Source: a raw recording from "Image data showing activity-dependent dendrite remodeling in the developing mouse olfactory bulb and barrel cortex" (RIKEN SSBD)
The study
The archive holds two-photon calcium imaging of the mouse olfactory bulb in the first postnatal week, when mitral cells prune their primary dendrites to a single glomerulus. Some recordings have no stimulus; others are odour trials.

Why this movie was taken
It is one of several amyl acetate trials in postnatal day 6 OSN-TeNT pups, whose olfactory sensory neurons express tetanus toxin light chain, a blocker of transmitter release; a control pup was also recorded, as narrow strip scans. GCaMP6f is in mitral/tufted cells (dendrites; glomerular layer inferred), imaged in vivo. Left: fluorescence in grey. Right: dF/F of the same field, black (0 or less) to pale yellow (0.3 or more), against a running 120 s median, so slow changes are suppressed. One plane, 509 x 509 µm; frames 1.288 s apart, each the mean of 3 scans, 0 to 599 s. Odour lasted some tens of seconds at unknown times; its dilution is given inconsistently (1/1000 or 1 in 100). Wakefulness is not recorded. Motion and bleaching are uncorrected; movement and focus drift alter both panels, and fine speckle is noise.

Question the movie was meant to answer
What calcium activity, if any, occurs in mitral/tufted cells during an odour trial when sensory neurons express the toxin?

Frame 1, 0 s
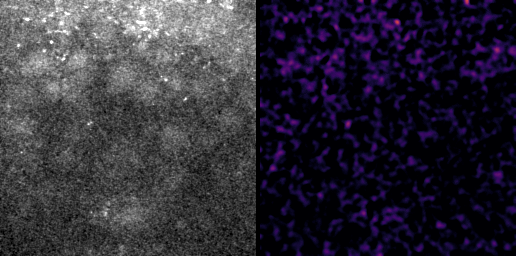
Mitral and tufted cells, the output neurons of the olfactory bulb, send primary dendrites into glomeruli, where olfactory sensory axons normally release glutamate onto their tufts. Each glomerulus collects axons from sensory neurons expressing one receptor, so an odour would ordinarily excite a particular subset of glomeruli, and the resulting calcium entry would brighten GCaMP6f. Here tetanus toxin light chain should cleave VAMP2 in the sensory terminals and silence that synapse, although the movie cannot show how complete the block is. Activity could still arise inside the bulb: in awake neonates, mitral cells show spontaneous activity that depends on glutamate from their own dendrites, survives naris occlusion, is absent from sensory neurons, and drives pruning to a single glomerulus [PMC11873734]. From about P3 it forms a patchwork of single glomeruli, so it should be recognisable here. The amyl acetate trial therefore tests whether the cells still respond to odour, fire on their own, or fall silent.

At this moment the network looks quiet. Hazy rounded patches some 50 µm across are probably glomeruli filled with labelled dendritic tufts, yet none stands out as a coherent rise in dF/F. Weak specks are dense over the brighter tissue, but the first frames of sibling trials from this pup look the same, so they probably reflect the start of imaging rather than firing. The small bright puncta could be labelled processes or autofluorescent material; their brightness alone does not indicate activity.

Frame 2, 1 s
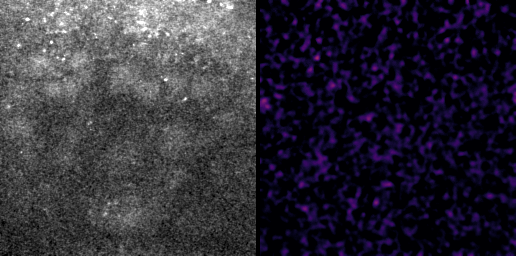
The mitral and tufted cells show no detectable glomerular response over this 1.3 s step, so the network still looks quiet. The dF/F specks have reshuffled rather than persisted: the loose grouping among the probable glomeruli at 0 s is gone, and the new specks neither fill a glomerulus-sized patch nor trace a dendrite. When many tufts in a glomerulus fire together, calcium should rise across the whole tuft-filled patch. A burst lasting seconds, as described for spontaneous activity in the neonatal bulb, should span successive frames, although a brief, weak event in a few dendrites could be lost in this noise.

The hazy patches keep their places, as expected of resting GCaMP6f fluorescence in stable dendritic tufts. This quiet pair says nothing yet about the toxin's effect, because odour may not be present and quiet intervals would also be expected between bursts.

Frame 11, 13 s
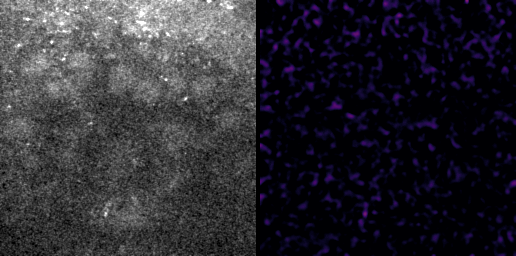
Tufts in two probable glomeruli may have undergone brief, weak calcium rises in this interval, but the network shows no sustained or widespread response. At 3 s, faint dF/F gathers into a patch matching one hazy glomerulus in the left part of the row, and a smaller patch appears over a neighbour. The first has faded by 5 s while a remnant lingers over the neighbour; a weaker grouping returns at the first site around 10 s, and neither stands out at 13 s.

Shared glomerular outlines make these better candidates for activity than the earlier specks. If real, they could reflect glutamate released among mitral and tufted cell dendrites, which would not need sensory terminals, or leftover sensory input if the toxin block is incomplete. A slight focus shift could also brighten tuft-rich patches, and the signal barely exceeds noise. With odour timing unknown, I would not call this an odour response; a stronger repeat at the same glomeruli would help.

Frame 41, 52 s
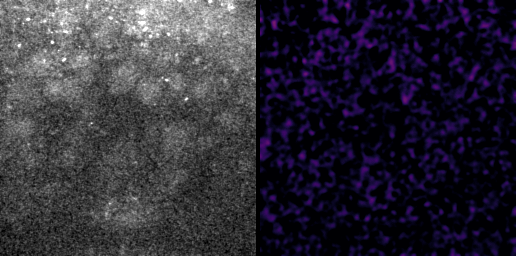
The mitral and tufted cells still show no convincing glomerular response, and the two candidate tuft patches from 3 to 10 s do not return as a stronger, repeated signal. Faint dF/F becomes denser across much of the field at 32 s, falls back by 39 to 45 s, and rises again at 52 s. It covers the dim tissue between probable glomeruli as well as the tuft-rich patches.

A synchronous network burst would be expected to raise calcium most clearly in the tufts. The tissue does not shift sideways by as much as a micrometre between frames here, so in-plane movement is not the explanation; a change common to the whole field, such as light delivery, absorption by blood or a small focus change, is more likely than firing. At 52 s a small grouping overlies part of a middle glomerulus, but it stands only about 0.02 dF/F above its surroundings, the most any glomerulus reaches in this interval.

The lack of repetition weakens the earlier candidates. This quiet cannot be credited to the toxin while odour timing is unknown.

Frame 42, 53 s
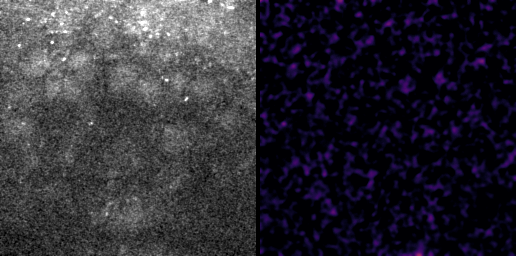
The mitral and tufted cells still show no clear glomerular response, and the field-wide dF/F rise at 52 s has already thinned one frame later. GCaMP6f calcium signals usually decay over several hundred milliseconds or more, so a drop within 1.3 s does not by itself exclude activity. But the rise covered dim tissue and tufts alike, which fits a brightness or focus change of the whole field better than firing.

Two small features merit watching. A compact grouping still overlies part of the middle glomerulus, with another over its neighbour, about 0.01 and 0.02 dF/F above their surroundings; either could be weak tuft calcium, but neither fills its glomerulus or clearly exceeds the scattered specks. A stronger spot lies on the very border of the field, where a faint patch is cut off. It could be dendrites of a partly imaged glomerulus becoming active, but dF/F is noisier along the border throughout, so noise is at least as likely. Persistence in later frames would favour activity.

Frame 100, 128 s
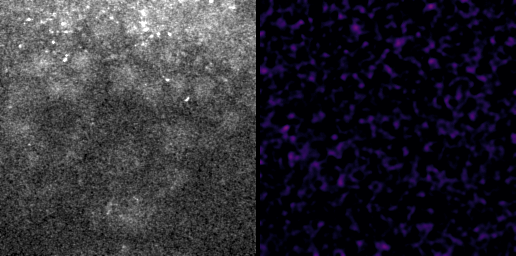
Mitral and tufted cells show one candidate tuft event in this interval, at about 77 s, against an otherwise quiet network. Faint dF/F gathers over a hazy glomerulus in the left part of the row, the same region as the 3 to 10 s candidates. It is absent at 66 s and gone by 90 s. A cluster confined to one tuft-rich patch, while most neighbouring glomeruli stay at noise level, is easier to explain by local dendritic activity than by a whole-field shift. Still, it stands only about 0.03 dF/F above its surroundings for one frame, an excursion that glomerulus-sized areas of dim tissue also produce.

If real, it would suit a brief local burst, perhaps driven by glutamate released between dendrites, though leftover sensory input remains possible. The middle-glomerulus and border spots from 53 s are gone by 66 s, so nothing supports sustained activity there. A tiny spot at 115 s is a one-frame flash a pixel or so wide, too small and brief for a tuft event. No other glomerulus shows a stronger rise between these views, and no lasting odour response is visible.

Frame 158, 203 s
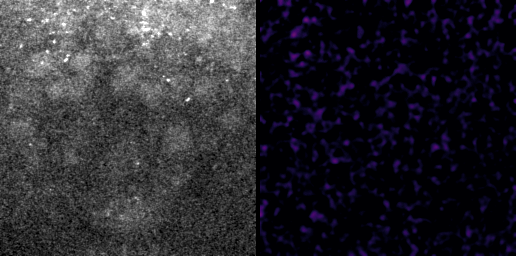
Mitral and tufted cells show no convincing glomerular response through 203 s, and nothing that persists from one view to the next. At 141 s a small dF/F cluster appears in the left part of the row, near one hazy glomerulus, but it is gone by 152 s. It lies close to bright puncta and covers only part of a tuft-sized area, so it barely supports the 77 s candidate.

At 165 s dF/F drops across most of the field, leaving a small grouping near the edge of a middle glomerulus that is absent by 178 s. Inhibition of the network is unlikely to explain the drop, because dim tissue falls along with the tufts; the tissue does not shift sideways, so a whole-field brightness or focus change fits better.

A strong odour response lasting tens of seconds should have spanned several of these views, about 12 s apart, and none is seen. Nor does any frame between them raise a glomerulus more than about 0.025 dF/F above its surroundings. Odour timing remains unknown, so this silence cannot yet be credited to the toxin.

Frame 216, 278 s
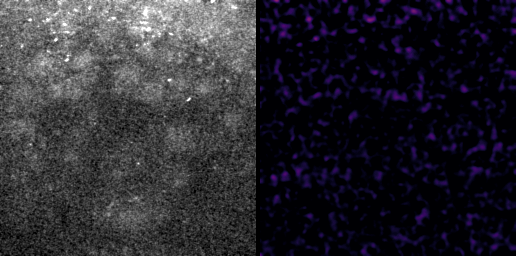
Mitral and tufted cells give one new candidate event, at about 240 s, and otherwise show no sustained glomerular response. A compact dF/F cluster about 25 µm across overlies the side of the isolated glomerulus where bright puncta form an arc, and misses most of its haze. It reaches about 0.06 dF/F, the strongest rise so far at that site, but is absent one frame before and one frame after. A subset of dendrites could have fired briefly, yet a single noisy frame over bright puncta could also produce it. At 235 s a left-row glomerulus rises about 0.03 above its surroundings, again for one frame.

The field-wide dF/F fall at 216 s and denser speckle at 253 to 265 s again include dim tissue, which argues against coordinated tuft activity. At 278 s dF/F forms faint lines and short specks without brightening any glomerulus. The puncta are no more streaked than in other frames and the tissue does not shift, so nothing here shows the pup moving. The left-row glomeruli do not repeat their earlier candidates over successive frames, further weakening them.

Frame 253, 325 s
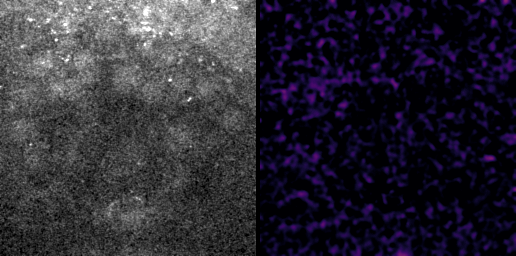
Mitral and tufted cells give brief, weak candidate signals at several glomeruli but still no sustained response. A dF/F cluster lies near a left-row glomerulus at 293 s. Another overlies the glomerulus at the field's left margin at 316 and 318 s, two successive frames, about 0.02 above its surroundings; it is gone by 325 s. At 325 s a broader patch gathers over the left-row tufts, near the 3 to 10 s and 77 s candidates. This recurrence modestly revives the case for local dendritic bursting there, which I had treated as weakening.

Caution remains. The 325 s patch extends beyond one glomerulus along the row while dF/F is denser across the field, and its excess is only about 0.02. The tissue does not shift, and the patch is about twice as strong as the same rows on the other side of the field, so scan-wide movement does not explain it; noise on top of a field-wide brightening could. The isolated glomerulus keeps both its haze and its arc of bright puncta, without a matching dF/F patch. The intense spot at 302 s is a one-frame flash, too small for a glomerular response. The field-wide dF/F drop at 310 s again says little about inhibition.

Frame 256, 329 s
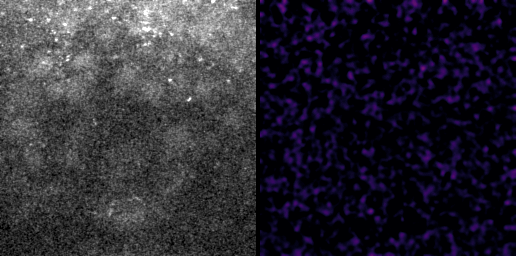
Tufts in the left-row glomeruli may be ending a brief calcium rise: the 325 s dF/F patch is followed at 327 s by a smaller, weaker one, which breaks up at 328 s and is gone by 329 s. Over the left-row glomerulus nearest the patch, dF/F falls from about 0.04 to 0.03 and then to zero. A loss over about 3 to 4 s would suit a short local burst reported by GCaMP6f, and this is one of the few candidates to span two successive frames.

The size argues for caution. The 327 s patch is centred roughly a glomerulus's width from the first, over the adjoining tufts, and stands less than 0.02 above its surroundings, within the range of noise in tissue without glomeruli. Activity passing between neighbouring tufts is possible, but two unrelated noise clusters would look the same. The tissue does not shift sideways during these frames, so movement is not needed to explain the change. This only weakly supports the bursting I revived at 325 s.

The isolated glomerulus shows no matching dF/F rise, and no odour response lasting tens of seconds is evident.

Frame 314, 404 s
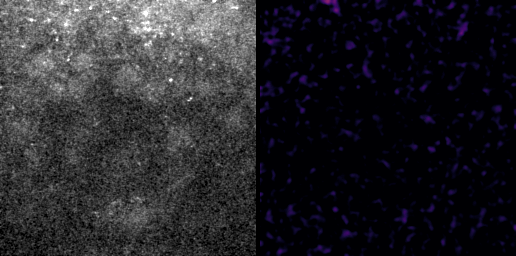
Mitral and tufted cells show no convincing glomerular response through 404 s, and the left-row tufts do not repeat their 325 s rise, so the case for recurrent bursting there weakens again. At 354 s faint dF/F gathers by the edge of a middle glomerulus, but it straggles into the dim tissue beyond and is gone by 367 s. That shape fits noise better than a tuft burst confined to one glomerulus.

At 404 s dF/F falls over much of the field, including dim tissue, so I would again not read it as inhibition. The stronger spot remaining lies among the bright puncta rather than over a glomerulus. The isolated glomerulus keeps its haze and its bright puncta without a matching dF/F patch.

No glomerulus rises more than about 0.02 dF/F above its surroundings in any frame of this interval, so a strong response, brief or lasting, is not hidden between the views.

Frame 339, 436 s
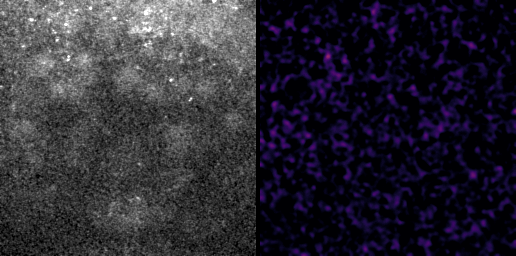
Mitral and tufted cells still show no convincing glomerular response, and the field-wide dF/F drop at 404 s has reversed by 409 s. The recovery again includes dim tissue, so a brief brightness or focus change explains it better than inhibition lifting from the tufts. dF/F then thins somewhat toward 431 s and thickens across the field at 436 s.

At 436 s a loose grouping overlies part of a left-row glomerulus, in the region of the earlier candidates. Its strongest speck falls on a bright punctum beside the tufts, and nothing comparable was there at 431 s, so it adds little support for local bursting. A faint gathering also partly overlaps a glomerulus farther right, but it spreads into the tissue around it. The intense spot in dim tissue near the isolated glomerulus at 431 s is a one-frame flash a few micrometres across, far too small for a glomerular event.

No frame here raises a glomerulus more than about 0.025 dF/F above its surroundings, so a strong response lasting tens of seconds has not been missed.

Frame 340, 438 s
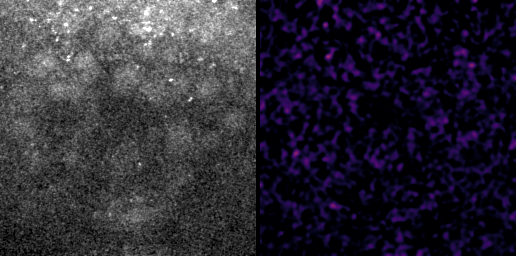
Mitral and tufted cells show no clear glomerular response in this step, though one weak candidate lasts into a second frame. The faint dF/F gathering noted at 436 s near the glomerulus to the right is still there and slightly more compact. Slow GCaMP6f decay after a small tuft burst could carry it across both frames. However, it now lies toward one edge of the glomerulus instead of filling it, and stands only about 0.015 above its surroundings, so noise is at least as likely.

The left-row grouping has largely broken up, leaving its strongest speck on the same punctum, which further weakens the case for bursting there. A new cluster farther right lies close to the bright puncta and is no stronger. dF/F across the whole field is near its highest, in dim tissue and tufts alike, which fits a brightness or focus change better than coordinated firing, and the tissue does not shift sideways.

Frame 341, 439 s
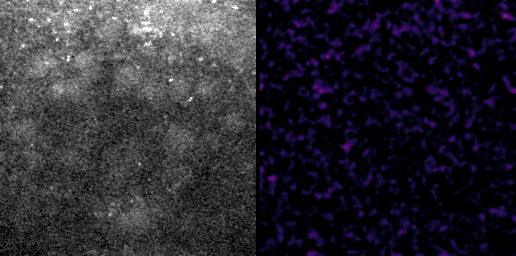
The left-row tufts give one of the strongest local candidates so far: a compact dF/F cluster overlies the left-row glomerulus farther from the puncta-rich tissue, whose hazy tufts also look slightly brighter. Its dF/F reaches about 0.045 against 0.01 around it, while no other glomerulus stands out. This match is what a local dendritic burst would give, yet the rise is small and uneven across the glomerulus, and part of it sits around a small bright spot. It needs to persist to count as activity.

Elsewhere mitral and tufted cells show no clear glomerular response, and the candidate that lasted from 436 to 438 s ends here. The dF/F gathering at the edge of the glomerulus to the right has dispersed into specks. A weak tuft transient could fade within one frame, but the signal never filled its glomerulus, so noise remains likelier. A faint patch over another glomerulus farther right trails beyond its outline. The puncta are no more streaked than usual and the tissue does not shift, so movement does not explain the left-row cluster.

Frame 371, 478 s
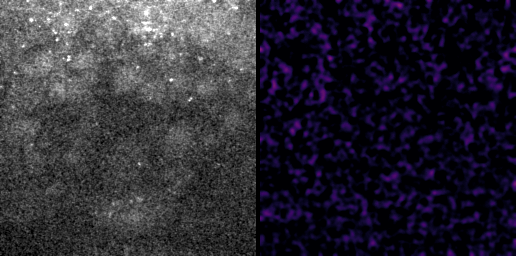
Mitral and tufted cells still show no sustained glomerular response. One frame after the 439 s cluster, at 440 s, a weaker patch about 0.02 above its surroundings lies over the adjoining left-row glomerulus instead, and by 445 s only scattered specks remain. Activity passing between neighbouring tufts could do this, but so could two noise clusters. By 452 s dF/F is low across most of the field, and without persistence I would not count the pair as activity.

At 478 s dF/F thickens abruptly after staying sparse through 471 s. Strands cross the left-row region without filling a glomerulus, and the rise extends into dim tissue far from the row. Some bright puncta-rich tissue stays dark in dF/F. Dendritic firing should favour the tufts, and the tissue does not shift sideways, so a field-wide brightness or focus change fits better, although weak tuft activity could be hidden beneath it.

The isolated glomerulus shows no matching dF/F patch. A strong odour response lasting tens of seconds is excluded here, since no glomerulus exceeds its surroundings by more than about 0.025 dF/F in any frame.

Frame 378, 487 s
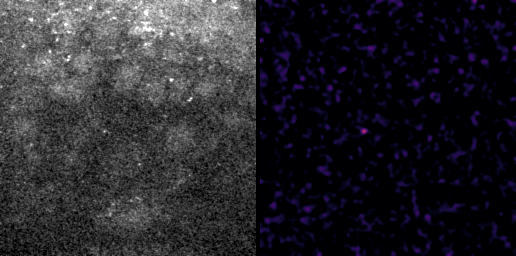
Mitral and tufted cells still show no sustained glomerular response, though the left-row tufts give two more weak candidates. At 479 s a compact dF/F cluster lies at the edge of the left-row glomerulus active at 439 s. At 480 s it is gone, and another overlies part of a neighbouring glomerulus nearer the puncta, whose tufts look slightly brighter. Brief local bursts in separate glomeruli could do this, but each cluster covers only part of its glomerulus, lasts one frame, stands less than 0.02 above its surroundings and rises from a field already dense with speckle.

That field-wide rise remains through 480 s, then thins by 483 s in tufts and dim tissue alike. Its lasting a few seconds does not make it neural; a brightness or focus change still fits better than network firing.

The intense spot at 487 s is a one-frame flash a pixel or so wide in the dim tissue beyond the row, far too small for a glomerular response. It could be detector noise or a particle crossing the plane.

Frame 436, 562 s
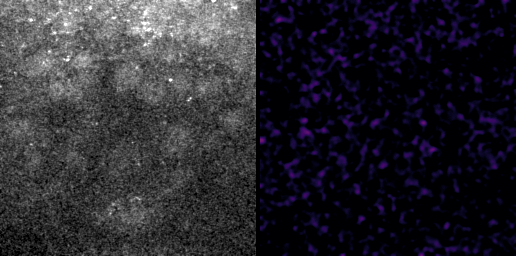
The left-row tufts give the largest local candidate of the recording so far, at 546 s: dF/F over the left-row glomerulus beside the paired bright puncta reaches about 0.047 against 0.01 around it, covers roughly half of the glomerulus, and the hazy tufts look slightly brighter. It is absent one frame before and one frame after. A brief tuft burst could rise and decay within that time, but a single weak frame does not establish one.

Otherwise mitral and tufted cells show no convincing response through 562 s. The flash at 487 s is gone. dF/F thickens across the field at 500 to 511 s and thins by 524 s, in dim tissue as well as tufts, so a brightness or focus change remains likelier than network firing. At 511 s a small grouping overlies part of the isolated glomerulus, and at 537 s a spot falls on a faint elongated process, possibly a dendrite, between that glomerulus and the right-hand one. Neither persists into the next view.

No other frame brings a glomerulus more than about 0.025 dF/F above its surroundings, so a strong odour response lasting tens of seconds did not occur here.

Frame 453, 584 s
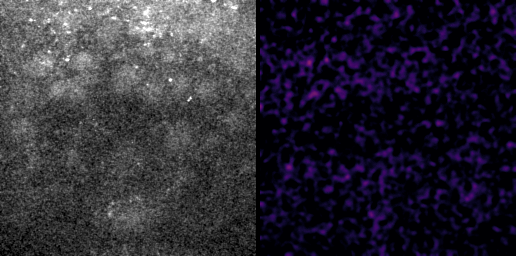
The tufts of the left-row and middle glomeruli may have undergone a slight shared calcium rise at 584 s, but mitral and tufted cells otherwise show no sustained response. dF/F is lowest near 573 s, recovers by 576 to 580 s, then becomes densest along the row at 584 s. The hazy tufts there also look clearer, and a small dF/F cluster overlies part of the left-row glomerulus active at 439 s. Averaged over the left-row glomeruli and their nearest neighbour, dF/F stands about 0.014 above the tissue around them. Weak firing across neighbouring glomeruli could produce this match.

However, dF/F also rises between the glomeruli and in dim tissue farther away, while a zone between them stays low. The rise is stronger on the left of the row than on the right and the tissue does not shift, so scan-wide movement is a poor explanation; uneven noise on a field-wide brightening is a better one. Earlier spots at 565 and 569 s lie mostly outside tuft patches and do not persist. No single glomerulus exceeds its surroundings by more than about 0.025, so there is no strong odour response in this interval.

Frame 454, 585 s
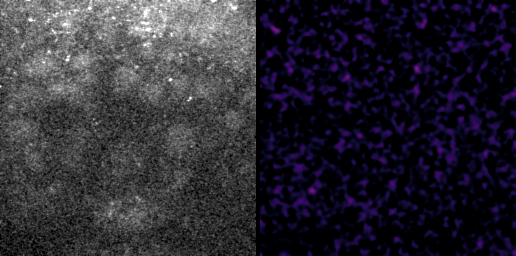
The shared calcium rise suspected in the left-row and middle tufts does not last: one frame later, dF/F along the row has broken into scattered specks, the glomeruli no longer exceed the tissue around them, and the cluster over the left-row glomerulus is gone. A weak tuft transient could fade this fast, but the quiet zone beyond the row fills with speckle at the same moment, in dim tissue as well as tufts. A rise that changes place without respecting tufts fits noise on a field-wide brightness change better than firing passing between glomeruli, so the 584 s candidate weakens.

The right-hand glomerulus looks slightly clearer, and faint, broken dF/F strands overlap part of it where little signal was present before. A small dendritic burst could do this, but the strands stand only about 0.01 above their surroundings and do not fill the glomerulus. The isolated glomerulus has no matching dF/F patch. No sustained response is visible.

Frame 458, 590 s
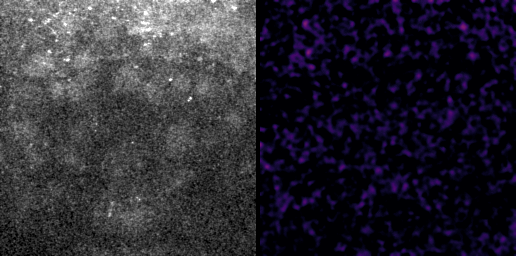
Mitral and tufted cells still show no clear glomerular response. The strands over the right-hand glomerulus at 585 s thin out by 586 s, which fits noise better than a tuft burst. At 589 s a dF/F strand runs close to a faint oblique process, possibly a dendrite, near that glomerulus. A brief dendritic calcium rise could do this, but at 590 s the strand is gone while the process keeps the brightness it has had throughout, so noise is at least as likely.

At 590 s a compact cluster touches the edge of the same glomerulus without filling it. Rises near the left row lie among puncta, while most of the row stays low, and the isolated glomerulus shows no dF/F patch. No glomerulus exceeds its surroundings by more than about 0.02.

This continued quiet would suit silenced sensory terminals, but it also includes the spontaneous bursts that do not need them, and with odour timing unknown it does not demonstrate the block.

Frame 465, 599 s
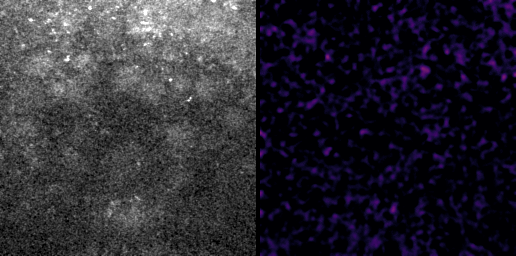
Mitral and tufted cells end the recording without a convincing glomerular response. At 591 s a small dF/F cluster overlies part of a middle glomerulus whose tufts look clearer, but it is gone by 593 s. At 599 s a weak patch overlies part of the right-hand glomerulus, and a stronger spot lies among puncta beside the middle ones. Either glomerular cluster could be a brief dendritic burst, but each stands less than 0.02 above its surroundings, and neither fills its tuft or spans two frames.

Across the ten minutes, no frame shows a strong, coherent glomerular response: no glomerulus ever exceeds the tissue around it by more than about 0.04 dF/F. That fits silenced sensory terminals, but those alone would not explain the lack of spontaneous bursts, which in other work arise within the bulb and survive naris occlusion [PMC11873734]. Another OSN-TeNT pup in this dataset shows repeated glomerulus-filling rises above 1 dF/F, so the toxin does not by itself silence the network. This pup's state, the tissue's health or weak indicator signal could contribute. Attributing the quiet to the toxin would need the odour times and a matched control.

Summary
Mitral and tufted cells extend dendritic tufts into glomeruli, where olfactory sensory axons normally release glutamate; the resulting calcium entry would brighten GCaMP6f. Here tetanus toxin light chain should block that release, leaving incomplete block or transmission within the bulb as possible sources of activity. Throughout the ten minutes, hazy patches, probably glomeruli filled with tufts, kept their arrangement while the tissue slid about 10 µm sideways, but none showed a strong, coherent rise in dF/F. Weak candidates appeared over the left-row tufts at 3 to 10, 77, 325 to 327, 439 and 546 s, and elsewhere at 240 and 316 to 318 s. Most lasted one frame, and no glomerulus exceeded its surroundings by more than about 0.04 dF/F. Field-wide rises at 52, 438, 478 and 584 s and falls at 165, 310 and 404 s changed dim tissue and tufts in similar proportion. The tissue did not shift sideways by as much as a micrometre from frame to frame, so whole-field brightness or focus changes explain them better than movement, network firing or inhibition.

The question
The movie answers this partly. I saw no convincing mitral or tufted cell calcium response: in no frame does a bright glomerulus-shaped dF/F patch appear, and the strongest spots, as at 302 s, are one-frame flashes a few micrometres wide. The largest glomerular rises, at 439 and 546 s, barely exceed what same-sized areas of dim tissue produce. A response of about 0.05 dF/F filling a glomerulus would have stood out even in one frame, and one lasting up to about a minute should survive the 120 s baseline. Smaller, patchy or slower signals remain possible. The quiet cannot be credited to the toxin. Another OSN-TeNT pup in the dataset shows repeated glomerulus-filling rises above 1 dF/F lasting up to about 15 s, so sensory neurons expressing the toxin can coexist with vigorous mitral and tufted cell activity; whether that was spontaneous or odour-driven is unknown. Odour times and a matched control are still needed.

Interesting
1. The network lacks even spontaneous bursts. In awake neonates these arise within the bulb, form a glomerular patchwork from about P3 and survive naris occlusion [PMC11873734], so blocking sensory release should spare them. I am confident of the absence of strong bursts, not of its cause: the pup's state, tissue health, focus or weak indicator are all possible. Recording the state and testing whether direct stimulation brightens the tufts would help. The faint left-row candidates remain low-confidence and need motion-corrected traces with glutamate-receptor blockers.

2. Discrete tuft-rich patches remain visible although sensory release should be blocked. Tufts may gather in glomeruli without normal transmission; in other work, suppressing sensory-neuron activity left mitral cell pruning normal [PMC11873734]. I am fairly confident of the patches, but not of their identity or independence from release. Labelling sensory axons, verifying VAMP2 cleavage and tracing single mitral cells against controls would test this and whether pruning is altered.

3. The isolated glomerulus carries an arc of bright elements along one side, present all through the movie without a matching sustained dF/F rise; the 240 s spot lies on this side. These may be dendrites entering or skirting the tuft, or autofluorescent material. I am moderately confident of the structure, less of its identity; z-stacks with sparse labelling would test it.

